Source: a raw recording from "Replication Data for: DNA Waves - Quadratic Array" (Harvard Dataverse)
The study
Cell-free polymer physics, with no cells or enzymes. Solutions of purified, stained DNA are driven by pressure through a square array of fixed micropillars and filmed. DNA length (1 to about 166 kbp), concentration, buffer and pressure vary between recordings.

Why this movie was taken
It is one condition in that series, not chosen for what it shows, and may be uneventful. 20 kbp DNA, 422 ng/µL, in 5x TE with beta-mercaptoethanol (inferred 3%), nominal pressure 500 mbar; when pressure was switched on or off is unknown. Single panel, widefield fluorescence, 10x, mid-array (inferred). Grey is DNA-bound dye (YOYO-1 per the paper); brightness roughly follows local DNA amount and illumination. Pillars (pitch about 18 µm) and walls are dark. About 1.60 µm/pixel (inferred). 225 consecutive raw frames, 21.0 ms apart, 19 ms exposure, 13.24 to 17.96 s into a 31 s recording. Fixed contrast, gamma 0.8; brightness is not comparable with other movies. Single molecules are not resolved, flow direction is not recorded, and fluid can pass several pillars between frames.

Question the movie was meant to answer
How is DNA fluorescence distributed across the pillar array at this pressure, and does it change over time or stay uniform?

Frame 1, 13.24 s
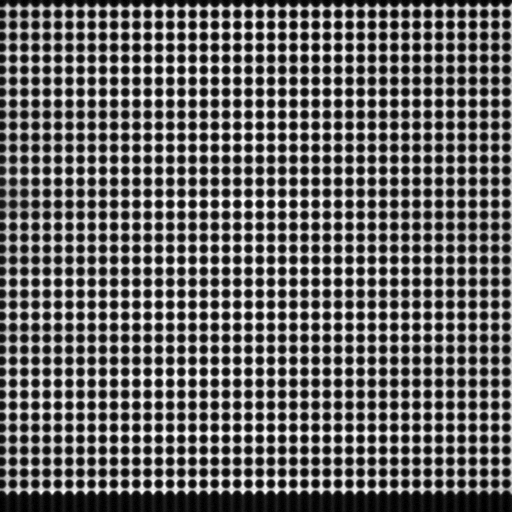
The system is a crowded solution of purified DNA threading through a fixed forest of pillars, with no cells or enzymes. Each 20 kbp molecule is about 7 µm long if stretched, but at rest it should coil to less than a micrometre across. For 48.5 kbp DNA, 400 ng/µL is about four times the overlap concentration [PMC10893274]; scaled to these shorter molecules, 422 ng/µL is probably two to three times overlap, so neighbouring coils should interpenetrate and make the fluid viscoelastic. Pressure drives it through the gaps, where molecules can be stretched and may not fully relax before the next pillar. In square arrays at high flow, longer DNA gathers into ordered waves of concentration and extension [PMC10893274]. The recording tests whether that happens here or whether the DNA stays evenly spread.

At this moment, dye-bound DNA fills the gaps throughout the array and is nearly uniform on a large scale. The clearest departure is a dimmer patch spanning a few pillar columns at the left edge, about midway between the side walls, with weaker broad shading elsewhere. Faint streaks run between pillar rows, parallel to the walls, and probably mark the flow axis. The patch could be locally depleted DNA or uneven illumination; one frame cannot separate these, nor show whether the fluid is moving. A DNA pattern might shift or fade, whereas an illumination pattern should stay put.

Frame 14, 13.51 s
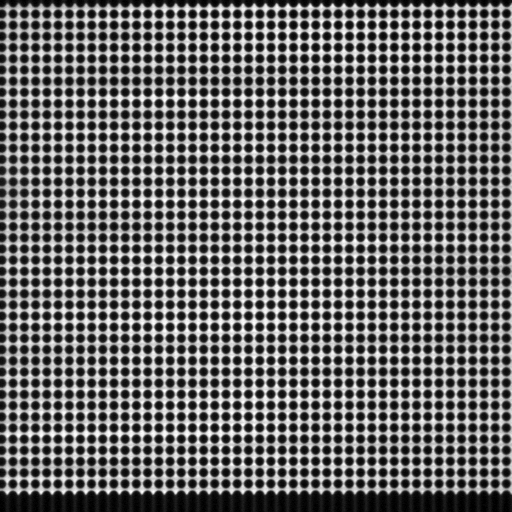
The DNA solution is streaming leftward through the array, carrying richer and poorer streaks along its lanes while its concentration stays nearly even on a large scale. From one frame to the next the whole pattern of streaks shifts by about three pillars, roughly 2.6 mm/s, so a molecule meets a new pillar about every 7 ms. One DNA-poor streak, just below mid-height and up to 13% below that lane's average, runs from right of centre to the left edge between 13.24 and 13.47 s. The dim patch at the left edge lightens within roughly 0.1 s, so at least part of it was a real difference in DNA amount. A weaker dimness remains there and could be uneven lighting.

Diffusion cannot explain this: a 20 kbp coil should wander only around a micrometre or less in 0.1 s, whereas the streaks cross many 18 µm pillar spacings. A compact, brightly stained body, perhaps a DNA clump, also moves leftward below mid-height, but at only 0.4 mm/s; it may be dragging along the floor or roof. The fluctuations are irregular, with no organised wave. They may come from elastic stress in stretched DNA, or simply from unevenly mixed solution arriving from upstream.

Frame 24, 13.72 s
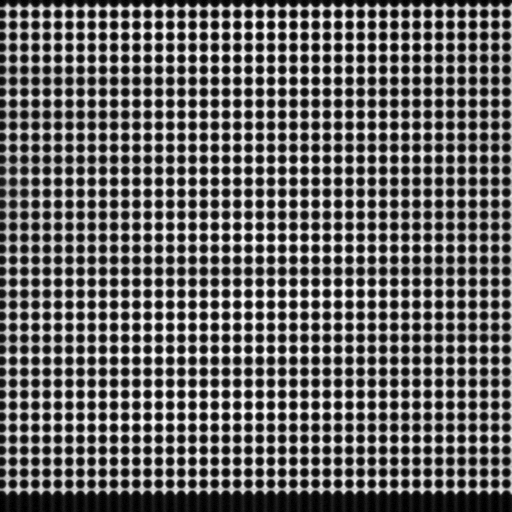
The DNA solution keeps streaming leftward in an almost even state, with differences in DNA amount that pass through without building into a pattern. The bright lane in the upper left at 13.51 s is gone by 13.72 s. Several neighbouring lanes there become poorer, by about 4% at 13.58 to 13.66 s, and are already recovering by 13.72 s. One of these poor streaks can be followed from left of centre at 13.51 s to the left edge by 13.70 s, at about 2 mm/s, so this is DNA-poor fluid passing out downstream rather than steady depletion.

The streaks are one lane wide but typically 10 to 15 pillars long, and even adjacent lanes change almost independently. Flow probably draws concentration differences out along the open lanes, while diffusion across an 18 µm pitch would take a minute or more. Motion during the 19 ms exposure smears them by only about three pillars. The dimness at both lateral edges persists, which favours uneven illumination for that part. No coherent front crosses the array, and whether elastic stress contributes remains unresolved.

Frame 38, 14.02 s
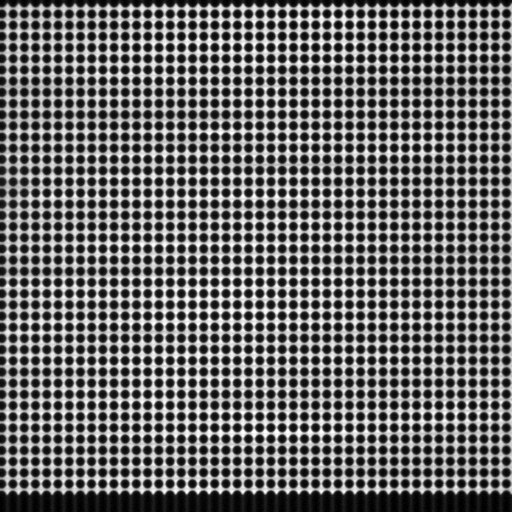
The DNA solution stays almost evenly spread as it streams leftward, and the slight depletion in the upper left proves temporary. The affected lanes are still dim at 13.77 s, brighten over roughly the next 0.1 s, and remain mostly even at 14.02 s, as DNA-poor fluid passes out and is replaced. A compact, brightly stained body, perhaps a DNA clump, gives an independent measure of the flow: it enters one lane in the upper third from the right at 13.87 s and is already left of centre by 14.02 s, moving at about 3 mm/s and smeared over some three pillars in each exposure. A small dim spot at the left edge, midway between the side walls, remains at 14.02 s, so that part is probably fixed: uneven illumination, or possibly a local obstruction.

At this speed each molecule meets a new pillar every 6 to 7 ms. In solution at this concentration 48.5 kbp DNA relaxes in about 1.4 s [PMC10893274]; a 20 kbp coil is probably faster, perhaps a few tenths of a second, but still far too slow to recover between pillars. The DNA may therefore stay partly stretched, yet any elastic stress it stores is not producing an organised concentration wave here.

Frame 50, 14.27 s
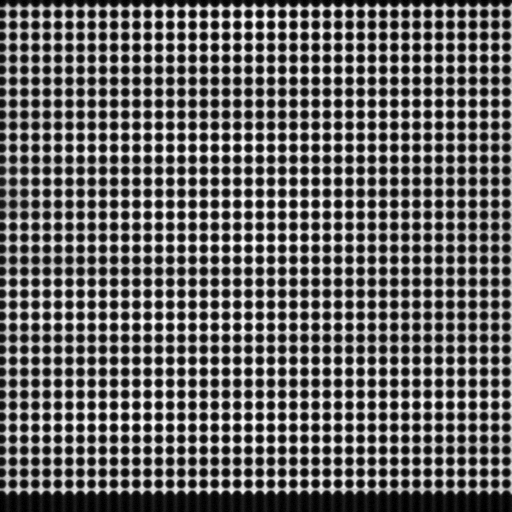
The DNA solution stays nearly even overall as one strongly DNA-poor streak is carried downstream along a single lane. In a lane just above mid-height, the streak lies slightly right of centre at 14.02 s, left of centre by 14.12 s, and reaches the left edge at about 14.23 s; by 14.27 s mainly the edge of that lane is dim. It moves at about 2.2 mm/s, so its molecules meet a new pillar about every 8 ms, with little time to relax. It also deepens on the way, from about 8% to 12% below that lane's average. That could be the streak being sharpened by the flow, perhaps by elastic stress, or simply its poorest part arriving.

The left-edge dimness at 14.27 s sits a row or two from its 14.02 s position, because passing streaks are superimposed on a small spot that stays put. Another lane below is also dim near that edge at 14.27 s. These streaks keep to single lanes, with no front or repeating band.

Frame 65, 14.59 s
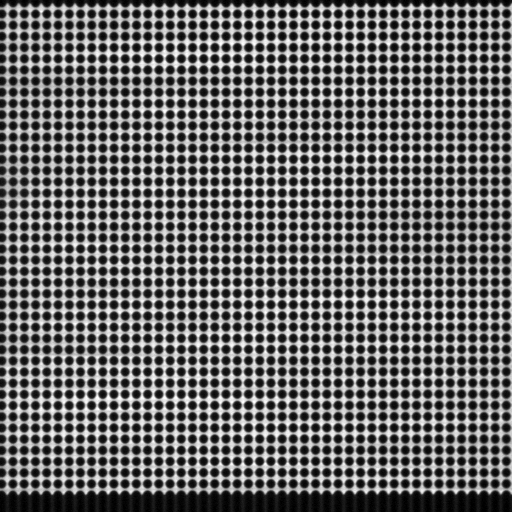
The DNA solution remains almost evenly spread, with short-lived differences between lanes that travel leftward with the flow. The DNA-poor lane at the left edge, below mid-height at 14.27 s, has largely evened out by 14.59 s. Several rows lower, another poor streak moves from the right side at 14.44 s to left of centre at 14.59 s, at about 2.3 mm/s, and deepens from roughly 9% to 13% below its lane's average. A streak thus stays identifiable over many pillars, which diffusion between lanes is far too slow to undo.

The right side around mid-height also carries poorer fluid. Lanes just below mid-height are poor there around 14.25 s, and similar lanes are poor at the centre by about 14.33 s and on the left by 14.5 s. Lanes at and just above mid-height turn poorer on the right around 14.50 to 14.59 s. The broad dimness is therefore a succession of poor streaks being carried through, lying over faint fixed shading on that side. If elastic stress is fluctuating between the pillars, it is not gathering DNA into a visible wave.

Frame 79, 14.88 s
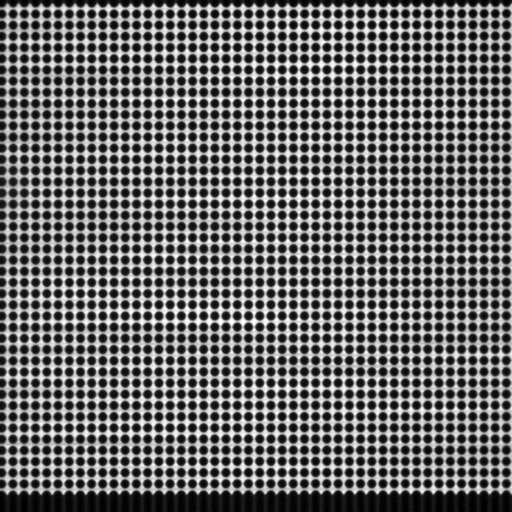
The DNA solution stays almost evenly spread, and the depletion on the right around mid-height is carried away. It is still present at 14.63 s, weakens by about 14.7 s, and the lanes at and above mid-height there match or exceed their average by 14.75 to 14.88 s. DNA-richer fluid arriving from upstream, on the right, has replaced it, so uneven lighting explains little beyond the lasting shading at the lateral edges.

The DNA-poor streak below mid-height completes its run: it spans several pillars left of centre at 14.59 s, lies closer to the left edge at 14.63 s and leaves the field by about 14.77 s. It is some 14% below its lane's average, about four times the usual lane-to-lane fluctuation, and clearly one parcel moving at about 2.3 mm/s.

By 14.88 s other streaks occupy different lanes, including left of centre. They form no front or repeating band, so flow is carrying separate streaks through without organising them. Whether elastic stress or uneven supply creates them remains open.

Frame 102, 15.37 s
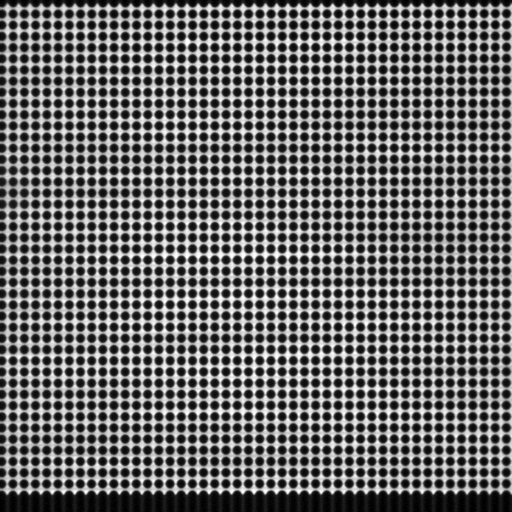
The DNA solution stays almost evenly spread, but DNA-poor streaks again coincide on the right around mid-height. Nearly level with its surroundings at 14.88 s, that area becomes poorer by about 2% over several lanes only around 15.3 s and is still patchily so at 15.37 s. By then lanes just above mid-height have also dimmed at the centre, as leftward flow at about 2.6 mm/s would carry them.

A long DNA-rich streak, about 10% above its lane's average, occupies a lane at mid-height. Its richest part moves from right of centre at 15.26 s to left of centre by 15.37 s, so richer and poorer fluid travel side by side in neighbouring lanes. Left of centre, several lanes around and below mid-height are slightly poorer at about 15.1 to 15.2 s and recover by about 15.3 s, too quickly for diffusion across lanes. Flow keeps exchanging DNA-poor and DNA-rich fluid, without any front or regular wave that would point to organised elastic instability.

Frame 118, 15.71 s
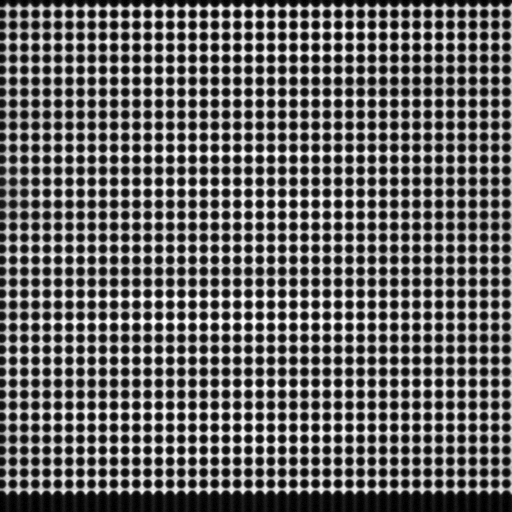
The DNA solution stays almost evenly spread, and the slight depletion on the right around mid-height is carried off downstream. It is clear at 15.37 s; poorer lanes just above mid-height are then seen at the centre and, by about 15.51 to 15.59 s, on the left, while the right side has recovered. DNA-poor fluid there comes and goes irregularly rather than building up.

A DNA-rich streak shows the same leftward transport. In a lane in the lower half, fluid up to 12 or 13% richer than that lane's average lies left of centre at 15.43 s, nearer the left side at 15.54 s and at the left edge by about 15.60 s. It is one parcel moving at about 2.2 mm/s, with its long tail following.

By 15.71 s, richer streaks occupy other lanes left of centre, while a poorer one, more than 10% below average, has entered a lane in the upper right since 15.61 s. The small dim spot at the left edge remains. Both richer and poorer streaks stay narrow, carried along lanes with no organised wave.

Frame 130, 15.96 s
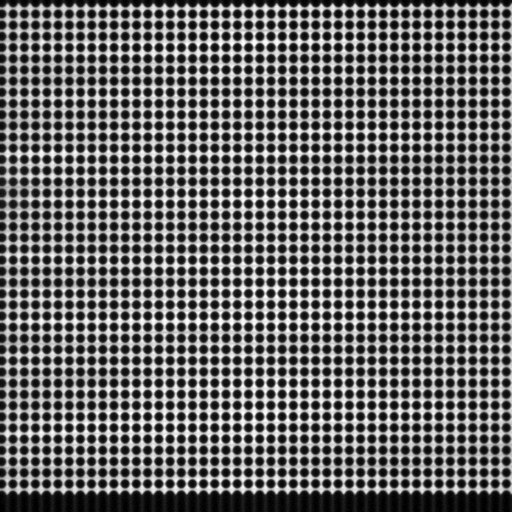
The DNA solution stays almost evenly spread, and leftward flow keeps replacing the richer and poorer fluid in individual lanes. The DNA-poor streak in the upper right at 15.71 s sweeps to left of centre by 15.78 s, at nearly 3 mm/s, faster than the 2.2 to 2.3 mm/s of several earlier streaks. The richer lanes left of centre at 15.71 s have largely passed by 15.96 s, and a few lanes near the left side, below mid-height, are now slightly DNA-poor instead. This exchange within a quarter of a second is again too fast for diffusion between lanes.

Lanes evidently do not all run at one speed, as expected if small differences in DNA amount change the local viscosity, or if lanes are fed unevenly. The small dim spot at the left edge persists while lanes around it change, favouring a fixed component such as uneven illumination or a local obstruction, with passing fluid altering its outline.

Stretched DNA may still be storing elastic stress, but the streaks do not join into a front or repeating band.

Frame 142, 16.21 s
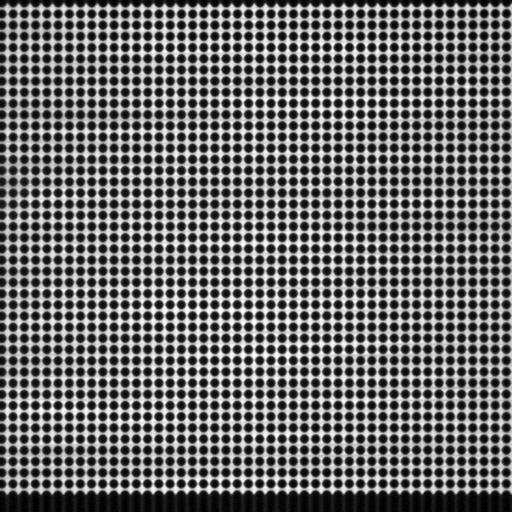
The DNA solution stays almost evenly spread while another DNA-poor streak crosses the array with the flow. Near mid-height, it is right of centre at 15.96 s, left of centre at 16.04 s, close to the left edge at 16.08 s, and by 16.13 s only its weak tail remains beside that edge. It is up to 13% below its lane's average and moves at about 3.2 mm/s, one of the faster streaks so far, so its molecules pass a pillar about every 6 ms.

The poorer lanes near the left side, below mid-height, seen at 15.96 s have mostly evened out by 16.21 s. Several lanes in the upper left have become DNA-poor by up to about 4% instead, from about 16.14 s. Flow is delivering uneven fluid lane by lane. Elastic stress could contribute to that unevenness, but no front or repeating band reveals an organised instability. The small dim spot at the left edge persists.

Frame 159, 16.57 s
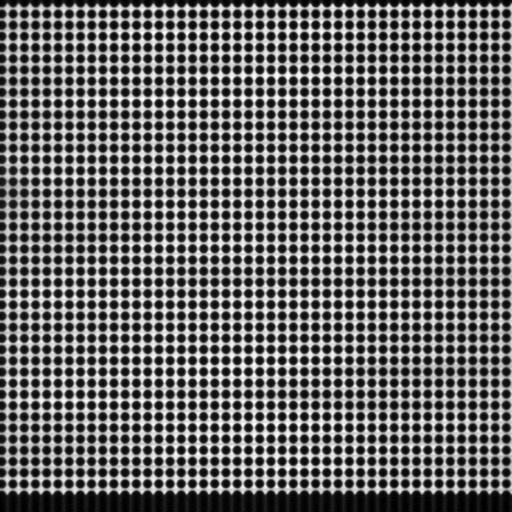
The DNA solution stays almost evenly spread, with the same lane-by-lane turnover carried leftward. The slightly DNA-poor lanes in the upper left at 16.21 s have mostly evened out by 16.57 s, and one lane there is now clearly richer. On the left, lanes just above mid-height are depleted by about 3% at 16.43 to 16.52 s; the strongest streak, some 10% below average, shifts toward the left edge and leaves by 16.52 s. Just below mid-height the opposite happens: several lanes on the left become about 4 to 5% richer around 16.43 s and fade by 16.57 s. Neighbouring groups of lanes thus carry poorer and richer fluid past each other at the same time.

A few lanes in the lower right are also slightly DNA-poor at 16.57 s. Depletion is therefore appearing in well-separated parts of the array, as expected if unevenly mixed fluid arrives in many lanes or weak elastic fluctuations redistribute DNA locally. Neither is distinguished here, and the patches form no front or repeating band. The small dim spot at the left edge persists.

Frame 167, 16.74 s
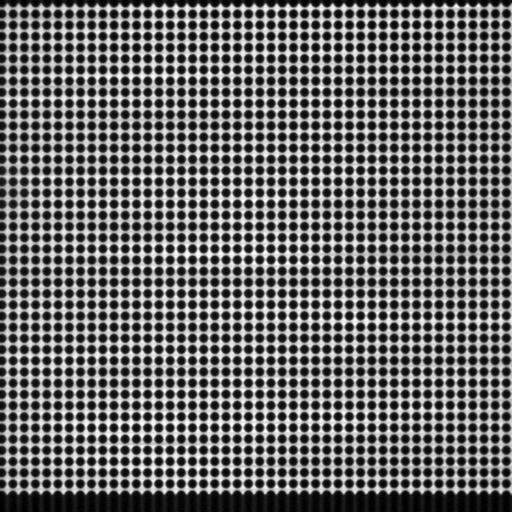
The DNA solution stays almost evenly spread, and the slight DNA depletion in the lower right is quickly exchanged. On average it has nearly gone by about 16.62 s, too fast for diffusion between lanes, but another poor lane near the lower side wall follows by about 16.68 s.

A DNA-poor streak just below mid-height shows the transport clearly. It lies on the right at 16.63 s, right of centre at 16.68 s and left of centre by 16.73 s, moving at about 2.9 mm/s and weakening from about 12% to 7% below its lane's average. A second poor streak enters from the right about two lanes higher from 16.67 s, reaching 12% below average by 16.74 s.

By 16.74 s these streaks and a few others leave the right side around mid-height patchily depleted, another irregular coincidence of poorer lanes there. The small dim spot at the left edge persists. Any elastic stress held by stretched DNA still gathers it into no front or repeating band.

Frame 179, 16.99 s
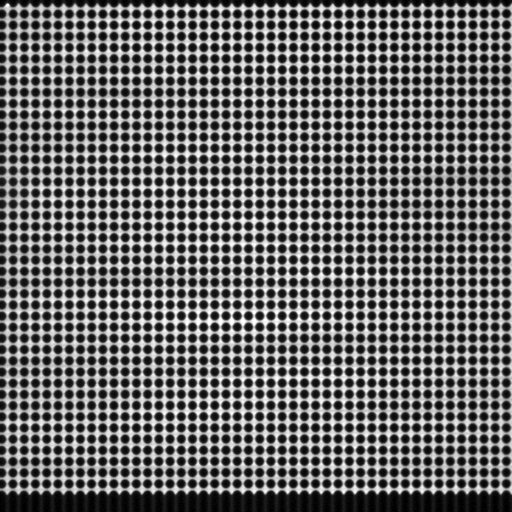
The DNA solution stays almost evenly spread, and the depletion on the right around mid-height passes downstream and is followed by another. That area is patchily poor at 16.74 s, and slightly richer than average around 16.82 to 16.89 s. From about 16.91 s a strong DNA-poor streak, some 13 to 14% below average, enters from the right several lanes higher. Since the lanes involved change each time, these returns are separate poor streaks rather than one persistent patch, seen against faint fixed shading on that side.

The DNA-poor streak around mid-height crosses the array with the flow: right of centre at 16.74 s, near the centre at 16.82 s, and at the left edge by about 16.96 s, at about 2.7 mm/s. In the upper half, a compact, brightly stained body, perhaps a DNA clump, enters from the right at about 16.89 s and also moves leftward, but at only 0.4 mm/s, so it is probably held back near the floor or roof, or by the pillars.

By 16.99 s, several lanes below centre are slightly richer. The differences form no front or repeating band.

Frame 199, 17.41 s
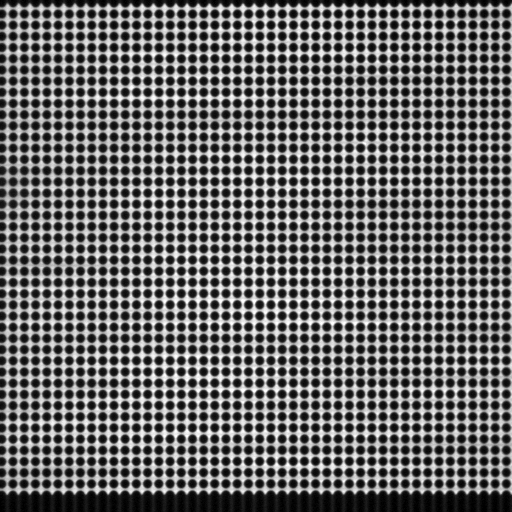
The DNA solution stays almost evenly spread, and several DNA-poor streaks cross it leftward with the flow. In a lane just below mid-height, a streak on the left at 16.99 s reaches the left edge by about 17.06 s, and another follows in the next lane down until about 17.17 s. A third, about a third of the way down the array and up to 15% below average, crosses from the right side at 16.99 s to near the left edge at 17.20 s, at about 3 mm/s. It keeps its identity over some 35 pillars, so crossing pillar after pillar does not mix it away.

On the right around mid-height, the depletion at 17.05 s largely evens out by 17.20 s, returns in other lanes at about 17.35 s and is weaker by 17.41 s. I see no regular timing in these returns. They are no larger than expected when lanes fluctuating independently happen to be poor together, so they need not reflect a coordinated patch. The small dim spot at the left edge persists but varies in strength, as passing fluid adds to a fixed part. Still no front or repeating band forms.

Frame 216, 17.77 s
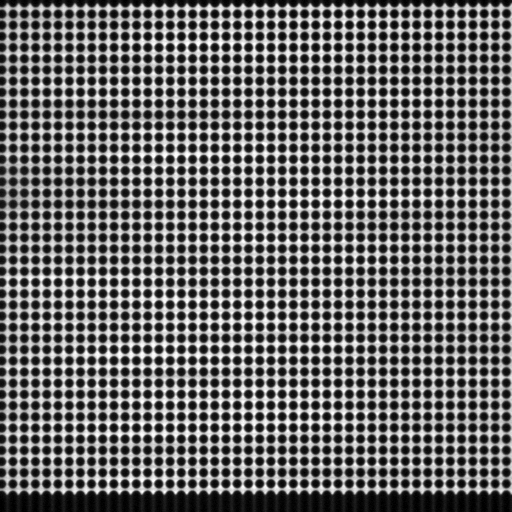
The DNA solution stays almost evenly spread overall, but the left side carries two broader groups of DNA-poor lanes in succession. First the upper left becomes about 2.5 to 3.5% poorer over many neighbouring lanes around 17.52 to 17.61 s, then partly recovers. Next, just above mid-height, poorer streaks reach from the left edge to left of centre by 17.71 s, and by 17.77 s the dimness is concentrated at the edge. The strongest streak there moves leftward at about 2.1 mm/s, so this retreat is poor fluid passing out downstream. The small dim spot at the left edge deepens at the same time, again pointing to passing fluid on top of any fixed part.

Lower down on that side, the poorer streak below mid-height at 17.41 s is gone by 17.48 s, and a lane nearby becomes strongly DNA-rich, about 14% above average, as a rich streak reaches the edge by 17.77 s. Adjacent groups of lanes thus change in opposite directions, as expected if uneven fluid arrives lane by lane, though weak elastic fluctuations could do the same. No front or repeating band develops.

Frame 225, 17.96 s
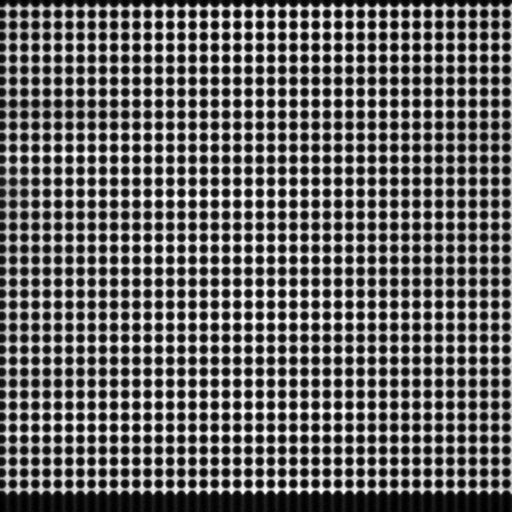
The DNA solution ends the recording almost evenly spread, still streaming leftward and exchanging lane-by-lane differences. The DNA-poor lanes on the left just above mid-height thin out from about 17.83 s, and by 17.96 s only faint dimness and the small spot at the edge remain. The richer lane just below them at 17.77 s has also evened out, while others higher up have become slightly rich, too fast for diffusion between lanes. Near mid-height, faint depletion moves from left of centre at 17.77 s to the left edge by 17.90 s. Lane patterns there still shift at about 2.6 to 3 mm/s, as at the start, so the flow has been steady throughout.

Over these 4.7 s, DNA neither accumulates steadily nor forms a front or repeating band. The typical fluctuation is slightly larger downstream than upstream, about 3.8% against 3.3% of a lane's average. Streaks are therefore mostly carried in from upstream, with perhaps a little added on the way. Molecules may still be stretched between pillars, but any elastic stress is not visibly organising their concentration; uneven supply and weak elastic fluctuations both remain possible sources of the streaks.

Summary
Pressure drives a crowded, probably viscoelastic DNA solution leftward through fixed pillars at about 2.6 mm/s, so each molecule meets a new pillar about every 7 ms, probably too often to relax between them. From 13.24 to 17.96 s, DNA stays almost evenly spread on a large scale, with richer and poorer streaks one lane wide and typically 10 to 15 pillars long. A lane fluctuates by about 3.6%, and the strongest streaks depart by 12 to 15%. Many can be followed across much of the field, for example poor ones at 14.02 to 14.23, 14.44 to 14.75 and 16.99 to 17.20 s. They pass any point within about 0.1 to 0.3 s, far faster than diffusion across the 18 µm pitch. Neighbouring lanes fluctuate almost independently. Streaks are slightly stronger downstream than upstream (3.8% against 3.3%). Nothing accumulates steadily, and no front or repeating band forms. Uneven supply and weak elastic fluctuations both remain possible causes.

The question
On a large scale, DNA fluorescence is nearly uniform and steady: the frames at 13.24, 14.27, 15.71, 16.74 and 17.96 s look alike. On a small scale it changes continually, as streaks are carried along the lanes. Modest lane-to-lane differences of a few percent also last throughout, including a richer group of lanes below mid-height. In a companion recording of the same field, before flow starts, the travelling streaks are absent but the dimmer lateral edges and the small left-edge spot are present. Those are therefore fixed features of the lighting or device, not products of this flow. The resting fluid shows some lane-group shading too, so only part of the lasting lane pattern is due to flow. The movie cannot show the cause of the streaks, or behaviour over the rest of the recording.

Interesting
Lanes do not all run at one speed: most streaks move at 2 to 3 mm/s, and DNA-poorer stretches tend to be faster (about 2.8 mm/s for the poorest, 2.3 for the richest). Richer fluid may be locally more viscous. The link is weak, so confidence is moderate. Faster imaging with tracer beads in lanes of known DNA content would test it.

The slight growth of the fluctuation downstream could mean that the pillars add to the streaks elastically. It could also come from unequal contrast across the field, so confidence is low. Imaging further upstream and downstream, and comparing much shorter DNA at matched flow speed, would separate these; elastic growth should weaken.

Several compact, brightly stained bodies creep leftward at about 0.4 mm/s, six times slower than the fluid (13.24 to 13.72 s, and from 16.89 s on), while another crosses at 3 mm/s from 13.87 s. They could be DNA clumps or contaminants, the slow ones dragging along the floor or roof. I am sure of their motion, unsure what they are. Focusing at different heights at higher magnification would show where they travel.

